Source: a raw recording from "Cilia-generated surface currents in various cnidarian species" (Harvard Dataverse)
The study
The authors filmed live cnidarians of many groups (corals, anemones, corallimorpharians, zoanthids, octocorals, hydrozoans, scyphozoans, cubozoans and a staurozoan) after applying a concentrated suspension of fluorescent beads, to trace any water movement along the body surface. There are usually three specimens or colonies per species, with no recorded treatments or controls.

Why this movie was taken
It is one recording of that survey, colony #3 of Stichopathes sp., a whip black coral (an unbranched axis bearing six-tentacled polyps). Beads of 63-75 µm are the bright dots, clumps or clouds, and discs when out of focus. Cilia are not labelled and no tissue stain is recorded; red tints depend on the fluorescence lighting. Single magnified colour view; the round black border is the edge of the optics. Orientation and time of bead application are unknown. Frames are 0.1001 s apart, 0.0 to 36.4 s of a 37 s video, assuming 29.97 frames/s is real time; one frame in 3 kept, shrunk 4.50x. About 17 µm/pixel (inferred). Beads can also move by sinking, leftover flow or the animal's own movements, and can stick in mucus; whole-view shifts, focus and brightness changes can come from the camera or operator.

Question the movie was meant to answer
Do beads near the colony move, and if so where, in which direction and how fast, or do they stay in place?

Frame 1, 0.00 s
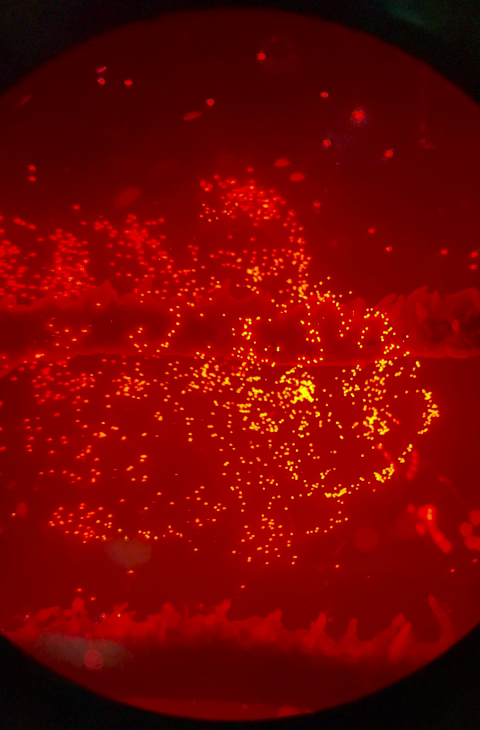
Stichopathes grows as a whip: a thin, horny, unbranched skeleton covered by living tissue that bears polyps, each with six tentacles that in black corals generally cannot be fully withdrawn. These animals feed on suspended particles and plankton, capturing them with stinging cells and mucus on the tentacles and passing them to the mouth. Cnidarian epidermis commonly carries cilia, and in some stony corals their beating stirs vortices reaching a millimetre or more into the water. The beads ask whether this black coral also drives surface currents, or depends mainly on ambient flow.

Two stretches of colony cross the view, either two pieces or one whip bent back on itself. Each bears a fringe of finger-like tentacles along one side, and the upper stretch has a nearly smooth opposite margin. The tentacles stand out from the tissue, so the polyps are not tightly contracted. Most beads lie in patches and arcs around and across the upper stretch and in the gap below it, with few at the lower fringe. Some are blurred, so they occupy different depths, and those overlapping the colony need not touch it. The curved bead fronts could record swirling water or simply how the suspension was delivered and settled; one frame cannot show movement.

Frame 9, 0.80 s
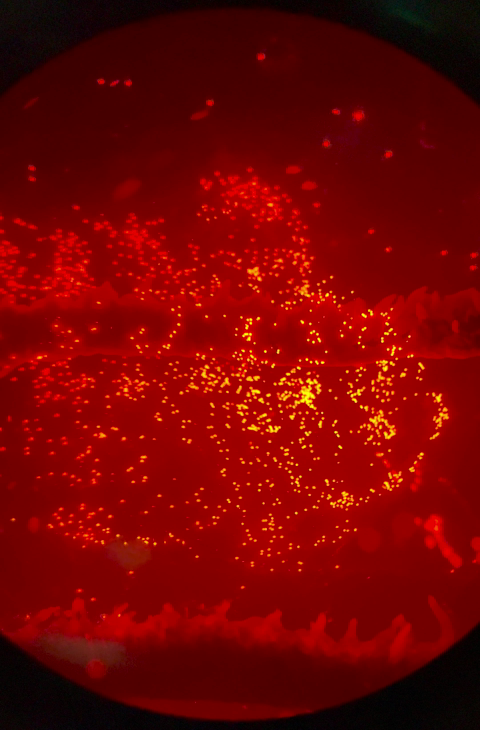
The bead suspension is still spreading over a still colony. Tentacles and tissue margins hold their positions, so neither polyp movement nor a camera shift explains the bead displacement. In the gap the patch fans outward from near the upper stretch's smooth margin: its leading arc advances roughly 0.2 mm along the whip (about 0.3 mm/s at first, slowing within the interval), the rim facing the lower stretch moves toward it, and beads farther back shift slightly the opposite way. Spreading in every direction at once fits a dense suspension sinking and spreading over the floor, not a current.

Isolated or blurred beads well beyond the upper tentacles instead share one oblique course at up to about 0.4 mm/s, while neighbours stay put, perhaps settled or stuck. That fits leftover flow at another depth.

Over the upper stretch, a sharp bead slides 0.17 mm forward along the whip (0.2 mm/s) while many nearby hardly move. Overlying water or ciliary driving by the epidermis could both do this.

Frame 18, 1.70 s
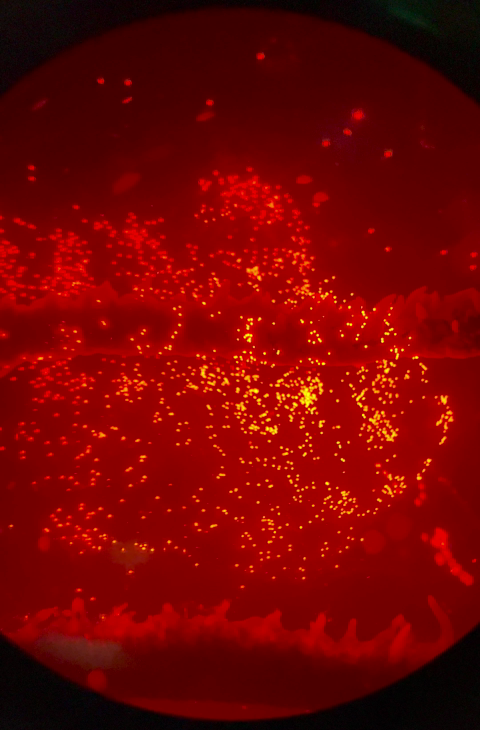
Most of the gap patch is losing speed as it keeps fanning out, around a colony that neither bends nor contracts a polyp. The outer arc covers about 0.1 mm in 0.9 s, along the whip and toward the lower stretch, clearly slower than before, while the dense clump behind it shifts about 0.05 mm. Beads crowded beside the upper tentacles barely move, perhaps because they are settled, held in mucus or in slow water near a surface.

Loose water keeps its own course. Lone beads far beyond the tentacles cover about 0.35-0.4 mm obliquely, and a defocused aggregate near the lower stretch travels about 0.3 mm the same general way, but a blurred bead far from the tissue slips slightly backward, so the layers do not all share one direction.

On the upper stretch a bead continues forward along the whip by 0.19 mm, its path bending as it goes, and a few beads on the polyp bases shift 0.1-0.2 mm toward the tentacles. Movement this close to tissue could be ciliary, though delivery flow is still strong enough to confuse it.

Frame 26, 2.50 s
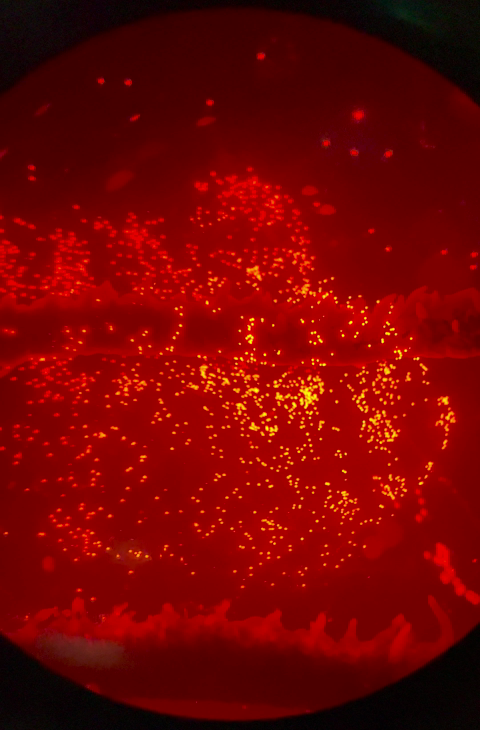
The suspension on the floor is settling while water at other depths keeps flowing, and the polyps hold their posture. The outer arc in the gap advances only about 0.05 mm in 0.8 s, a few of its beads 0.1 mm or more toward the lower stretch, and the dense clump is almost stationary. The crowd beside the upper tentacles also stays put.

Two lone beads beyond the upper stretch still move toward it by 0.3-0.35 mm, passing sharp neighbours that remain fixed, and the defocused aggregate travels about 0.3 mm toward the lower tentacles. Some strongly blurred beads instead drift slightly backward along the whip. Leftover flow layered by depth, perhaps with sinking, fits this.

The tissue itself shows a different pattern. Over the upper body beads continue forward along the whip by about 0.15 mm, while a few on the polyp bases move up to 0.15 mm toward the tentacles, against the oblique course of the loose beads. Ciliary driving at the surface would explain that opposition; the numbers are still small.

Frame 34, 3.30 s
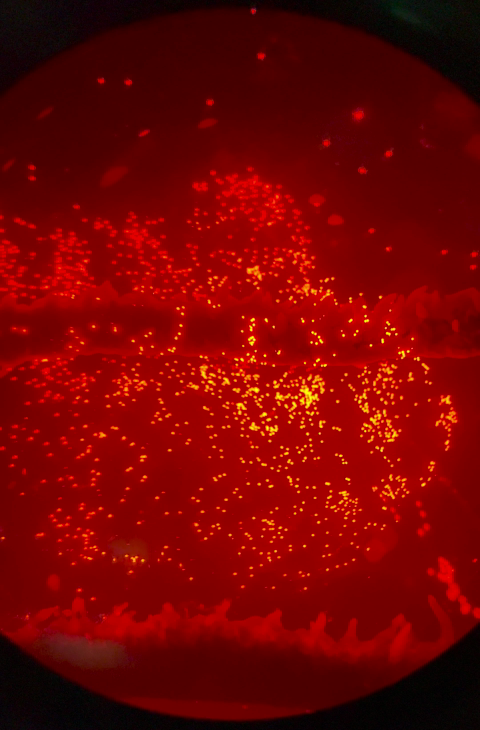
The beads on the floor of the gap have almost come to rest, but those on the colony have not. The outer arc advances less than 0.05 mm in 0.8 s, and the dense clump and the crowd beside the upper tentacles hardly move. These beads lie off the tissue, so their stopping shows delivery flow decaying and beads settling; it says nothing about cilia on the coral.

Water at other depths still flows: blurred beads just outside the arc travel 0.25-0.35 mm toward the lower stretch, as does the aggregate near its tentacles, and a lone bead beyond the upper tentacles covers about 0.34 mm, passing beads that stay fixed.

Over the upper body, a leading bead slides 0.18 mm forward along the whip and one behind it 0.1 mm. The leader's path bows toward the tentacles instead of following the loose beads' straight oblique line. A path shaped by the polyps suggests a stream close to the tissue, which cilia could drive, although the beads' height is unknown. No tentacle responds visibly.

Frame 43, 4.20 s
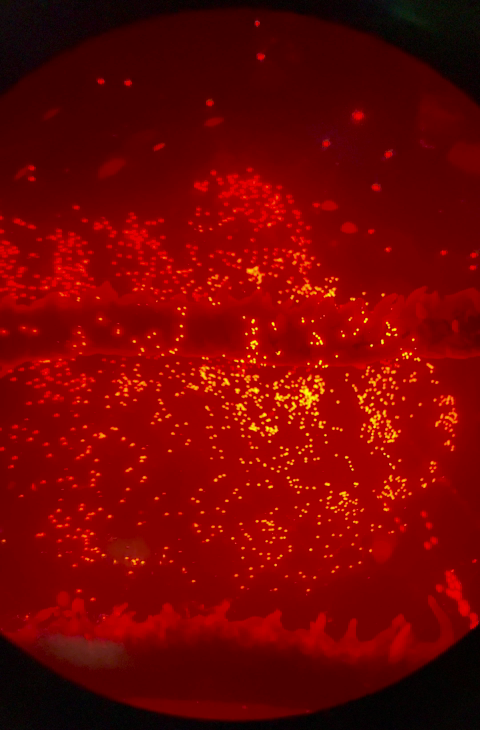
Movement now continues in two places, in the loose water and on the coral's own surface, while the floor between is nearly still. The outer arc and dense clump in the gap are close to rest, as is the crowd beside the upper tentacles; settled or mucus-held beads like these can no longer report weak flow.

Loose beads keep their oblique course. Lone beads beyond the upper tentacles cover about 0.35 mm in 0.9 s, and the blurred beads outside the arc and the aggregate near the lower tentacles move 0.25-0.35 mm.

Over the upper stretch about a third of the sharp beads still move faster than 0.05 mm/s, the leaders by 0.1-0.17 mm forward along the whip, while the adjacent gap stays put. Their speed has not fallen with the delivery flow. In other colonies of Stichopathes, beating epidermal cilia drive near-surface flow averaging 0.34 mm/s (PMC13319206), so these speeds are well within ciliary reach; water passing just above remains possible. No tentacle bends toward passing beads.

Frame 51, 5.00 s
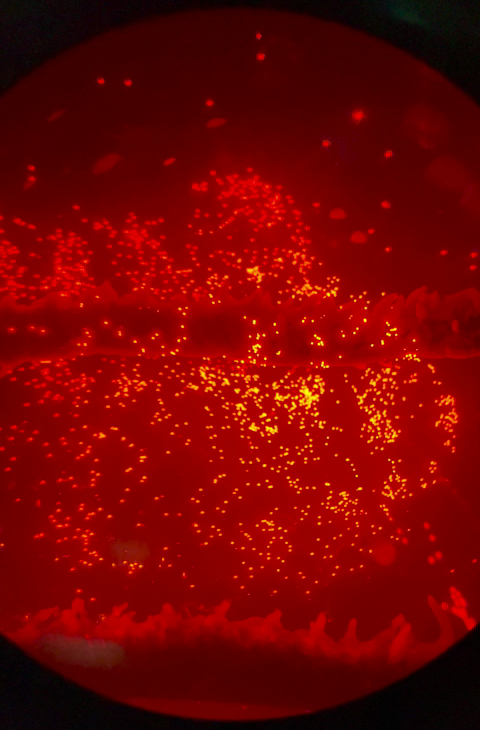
The colony shows no tentacle response, but its surface keeps moving beads. A defocused aggregate slides about 0.3 mm alongside a long tentacle on the lower stretch, and that tentacle neither bends nor curls. The two may lie at different depths, so this says nothing about whether contact would trigger capture.

Loose beads beyond the upper tentacles cover about 0.3 mm in 0.8 s, and the blurred group outside the arc moves 0.25-0.3 mm toward the lower stretch, while at least one strongly blurred disc far above the whip drifts backward. The outer arc and dense clump stay put.

Over the upper stretch beads slide forward and toward the smooth margin, the fastest by 0.17 mm and others by 0.05 mm or less. Unevenness does not argue against cilia: published flow on this genus differs between mouth, tentacle and polyp-free surfaces (PMC13319206), and beads touching tissue or mucus will lag behind those above it. Each of several beads in a column near mid-body leans the same way, along and across the body.

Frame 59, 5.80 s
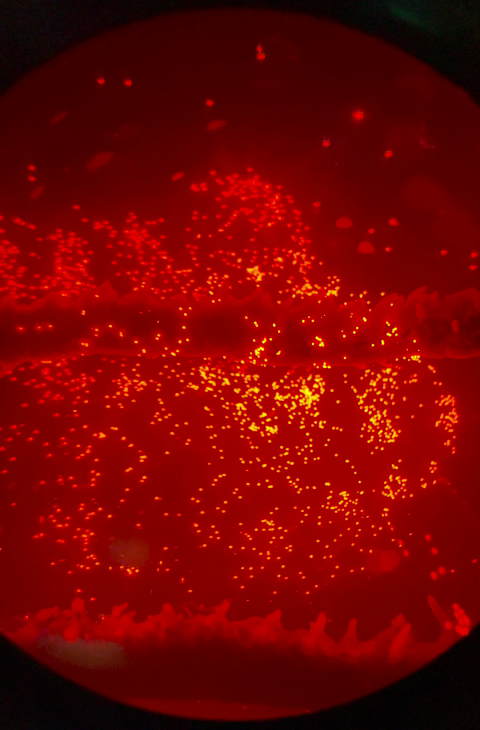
Beads on the upper body continue in an orderly stream past a passive colony. The leaders slide forward along the whip by 0.12-0.17 mm in 0.8 s, each bending at the same places along the polyps as the bead ahead, while other beads near mid-body slant 0.12-0.13 mm toward the smooth margin. Speeds near 0.2 mm/s have held since the start, whereas the floor beads stopped. A bead at a tentacle base moves about 0.1 mm toward the tentacles, opposite to the loose beads' drift. Shared bends and opposed directions are hard for one overlying current to produce, so local ciliary transport is now the simpler reading, though not proven.

The loose aggregate beside the long lower tentacle moves another 0.3 mm, and that tentacle shows no clear bend toward it. The blurred beads outside the arc cover about 0.25 mm toward the lower stretch. Far beyond the upper tentacles, one lone bead closes on a neighbour that stays fixed, so they are probably in different layers, one drifting and one settled. The arc, dense clump and crowd beside the upper tentacles remain stationary.

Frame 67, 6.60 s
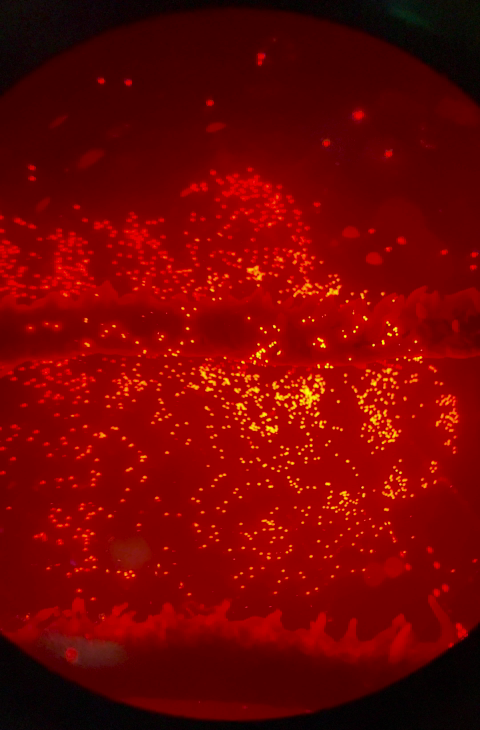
The coral's upper surface still carries beads forward while loose beads cross above it. Three leaders over the upper body each cover 0.17-0.19 mm in 0.8 s, and others near mid-body slide 0.14-0.19 mm obliquely toward the smooth margin. A bead at the tentacle bases moves 0.09 mm the other way, toward the tentacles. Beads parting toward the tentacles on one side and toward the smooth margin on the other suggest surface transport following the polyps' anatomy.

A blurred aggregate crosses the lower stretch from the tentacle fringe over the body by about 0.3 mm (0.35 mm/s), nearly straight across the whip. It neither stalls at the fringe nor sticks, and no tentacle curls, so it is probably passing above the polyps.

The loose aggregate beside the long tentacle slides out of view, uncovering more of that tentacle without visible bending. The blurred group outside the arc and a lone bead beyond the upper tentacles each advance about 0.3 mm. The arc and clump stay put.

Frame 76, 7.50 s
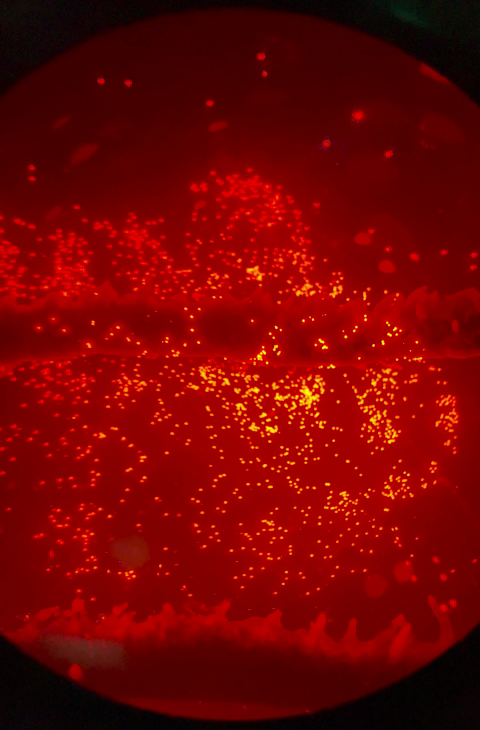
Two different movements now separate clearly around an animal that neither contracts nor reaches for particles. Loose beads run straight: far beyond the upper tentacles, the bead that was closing on a fixed neighbour has slipped past it and sits about 0.3 mm beyond, blurred beads nearer the tentacles advance 0.25-0.35 mm in 0.9 s, and the aggregate crossing the lower body continues 0.3 mm at an unchanged 0.35 mm/s. Another small group moves 0.3-0.4 mm and overlaps the long tentacle's tip without a bend, so it is probably above it, although a touch that triggers no response cannot be excluded.

Beads on the upper body instead curve. Several near mid-body slant forward by about 0.17 mm and then turn to run toward the smooth margin, gathering there, and beads at the tentacle bases and tips shift up to 0.09 mm outward along the tentacles. Cilia beating in different directions on different parts of the polyps could sort beads this way; overlying flow alone would not send them apart. The arc and dense clump stay put.

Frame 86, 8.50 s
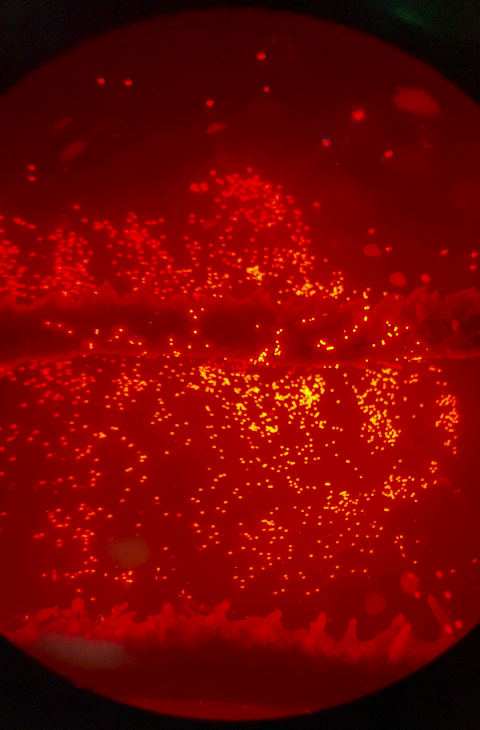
Loose beads pass the feeding surfaces without visible capture, while beads on the tissue keep travelling. Near mid-body two beads slide 0.17-0.18 mm in 1 s obliquely forward toward the smooth margin, and one beside the margin runs 0.13 mm forward along it. The body already holds far fewer beads than at the start, about 70 against nearly 120, although the floor patch beside it has lost none. Loss confined to tissue points to removal by the surface, by cilia, mucus or sliding, and not to a current sweeping everything.

The blurred aggregate crossing the lower stretch leaves the view without having visibly stuck. The small group that overlapped the long tentacle's tip has slid about 0.4 mm past it, leaving the tip straight and clear, which supports passage above the tentacle.

Beyond the upper tentacles, blurred beads move 0.3-0.4 mm obliquely, passing sharp neighbours that stay fixed. A large, strongly defocused aggregate enters farther out and moves at about 0.5 mm/s toward the whip but backward along it, so water at another depth flows in a different direction.

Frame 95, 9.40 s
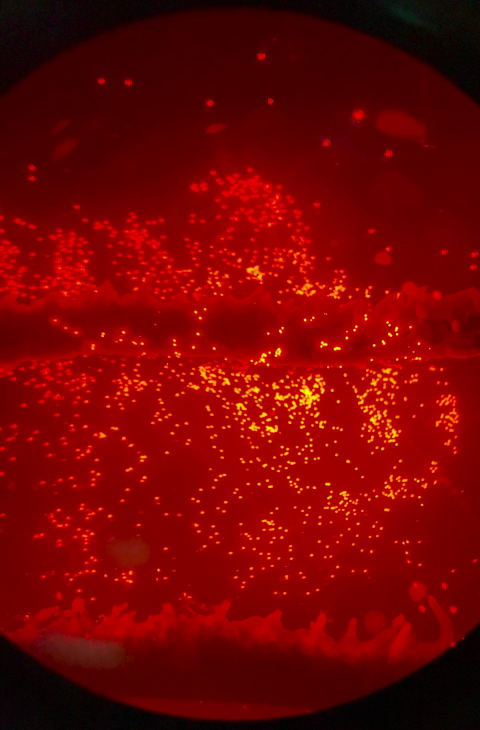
Loose beads reach the upper tentacle fringe, yet the polyps show no feeding response. Two blurred beads move 0.25-0.35 mm in 0.9 s and come to overlap or border the tentacle tips. They approach steadily, and the tentacles neither bend nor curl; contact is unproven because the beads are out of focus, so this does not test what happens at the epidermis.

Sharp beads on the tissue do. Over mid-body one slides 0.22 mm toward the smooth margin (0.25 mm/s) and another 0.13 mm, two near the margin run 0.12 mm forward along it, and two among the tentacles edge 0.06-0.07 mm outward. Their steady speeds and diverging courses fit ciliary transport, with adhesion probably holding the beads that hardly move.

The strongly defocused aggregate farther out keeps moving toward the whip and backward along it at 0.5-0.6 mm/s. Near the lower fringe, one blurred bead moves about 0.3 mm almost straight toward the tentacles, while a neighbour travels obliquely. These crossing paths again fit flow layered by depth. The arc and dense clump remain at rest.

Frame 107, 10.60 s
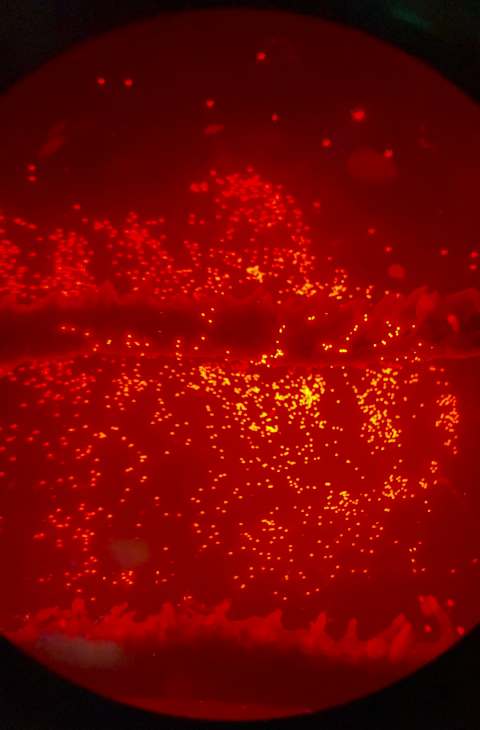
Loose beads drift in over the upper fringe without a tentacle reacting, while the tissue goes on moving beads at its own pace. Two blurred beads that had reached the tips advance another 0.3-0.5 mm in 1.2 s and overlap the tentacles and nearby body, neither stalling nor speeding up, so they are probably passing above the epidermis. A blurred bead near the lower fringe likewise slides about 0.35 mm onto the long tentacle's tip without a visible bend.

On the upper body, leading beads slide 0.2-0.24 mm forward and toward the smooth margin. One of a small row of beads lying closer to the tentacles has run forward along the body and now begins to turn toward the tentacles, against the course of the loose beads. Drag from overlying water would not turn it that way; cilia on the polyp could.

The strongly defocused aggregate travels about 0.7 mm toward the whip and backward along it (0.6 mm/s), while sharp beads beside its path remain fixed. This again points to layered background flow. The arc and clump rest.

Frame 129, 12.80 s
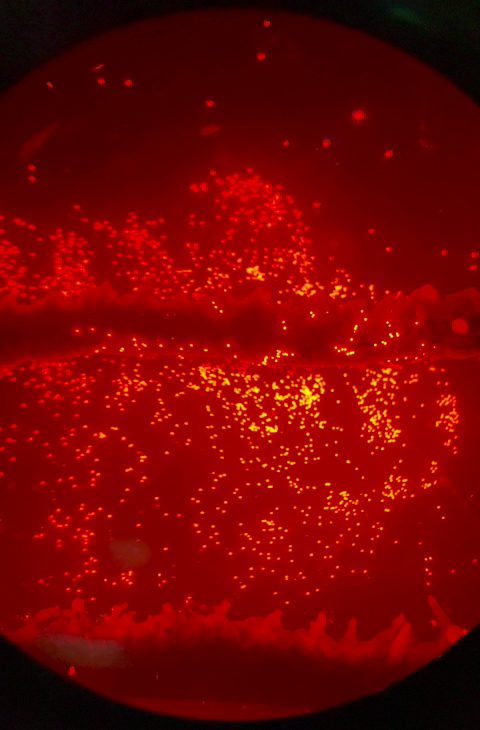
Beads on the upper polyps now turn visibly toward the tentacles, against the water passing over them. Two sharp beads that had been running forward along the body swing round and climb about 0.25 mm toward the tentacle bases in 2.2 s (0.1 mm/s), and another climbs 0.2 mm at a neighbouring polyp. Meanwhile blurred discs cross the same fringe the opposite way, by 0.5-0.7 mm (0.25-0.3 mm/s). A current dragging beads along could not move them against itself. In other Stichopathes, ciliary flow rises to the mouth and then spreads toward the tentacles (PMC13319206), so epidermal cilia are the likeliest motor here.

Toward the smooth margin the stream is undiminished: leading beads slide 0.33-0.44 mm forward (0.15-0.2 mm/s), while neighbours that barely move are probably stuck.

The discs neither stall at the fringe nor bend a tentacle, and a bead crosses the lower body almost straight at 0.4 mm/s. The large aggregate continues toward the whip but widens and fades, probably leaving the focal plane or dispersing. The arc and clump remain still.

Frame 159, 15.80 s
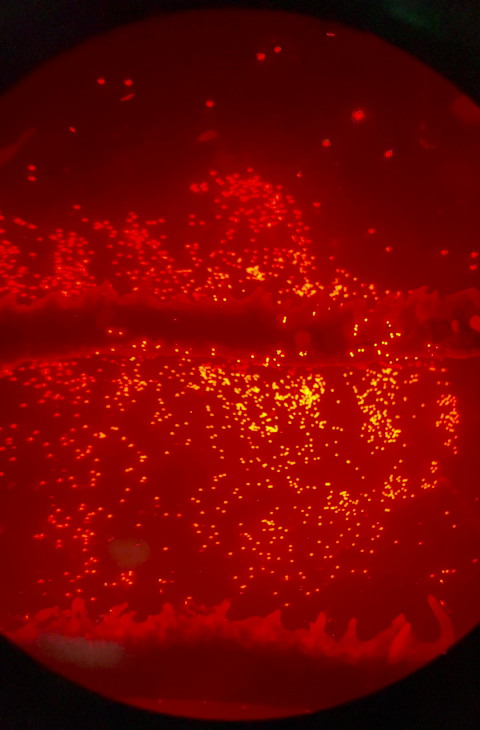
The coral's surface sorts the beads lying on it. On the side away from the tentacles, beads reach the smooth margin and run forward along it: a leading bead covers about 0.7 mm in 3 s (0.23 mm/s), and several farther back 0.45-0.55 mm. On the polyp side, beads climb 0.15-0.25 mm toward the tentacles at under 0.1 mm/s. Neither speed has fallen since the start, though the forward-drifting loose beads have slowed from about 0.4 to 0.2-0.35 mm/s. Surface motion that outlasts and ignores the change in the water fits ciliary driving, with mucus probably slowing or holding the neighbours that hardly move.

One blurred disc crosses the upper fringe and body at about 0.35 mm/s in a straight line, unlike the curving beads on the tissue beneath, and leaves upright tentacles behind it, so it probably passed above them without capture. Blurred beads far out slip backward at under 0.2 mm/s. The long lower tentacle looks more curved, but its tip stays put, so departing beads probably exposed its base. The arc and clump remain still.

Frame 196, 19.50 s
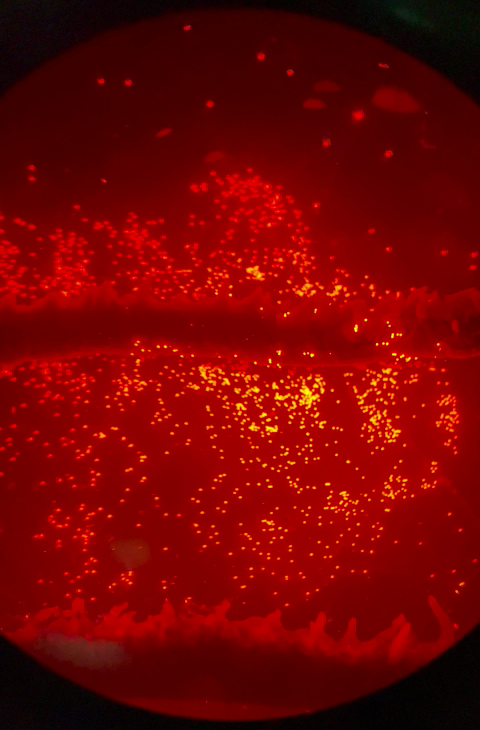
The stream along the smooth margin persists beneath water moving in quite different directions. Three leading beads run 0.5-0.7 mm forward along that margin (0.15-0.2 mm/s), no slower than before, and a bead on the polyp side curves 0.25 mm toward the tentacles. Far beyond the upper stretch a large, strongly blurred aggregate travels nearly 3 mm at 0.8-0.9 mm/s toward the whip and backward along it, then widens and fades, probably leaving the focal plane or dispersing. A second follows at about 0.7 mm/s, while sharper loose beads go forward and toward the whip at 0.15-0.35 mm/s. The beads on the tissue follow none of these changes.

In other Stichopathes, strong flow on the polyp-free side carries particles toward the tip (PMC13319206). If the smooth margin is that side, this stream is probably the same ciliary conveyor, although which end is the tip is not recorded.

Two beads near the tentacle bases do not move, so adhesion or slack water holds some. The arc, clump and tentacle postures are unchanged.

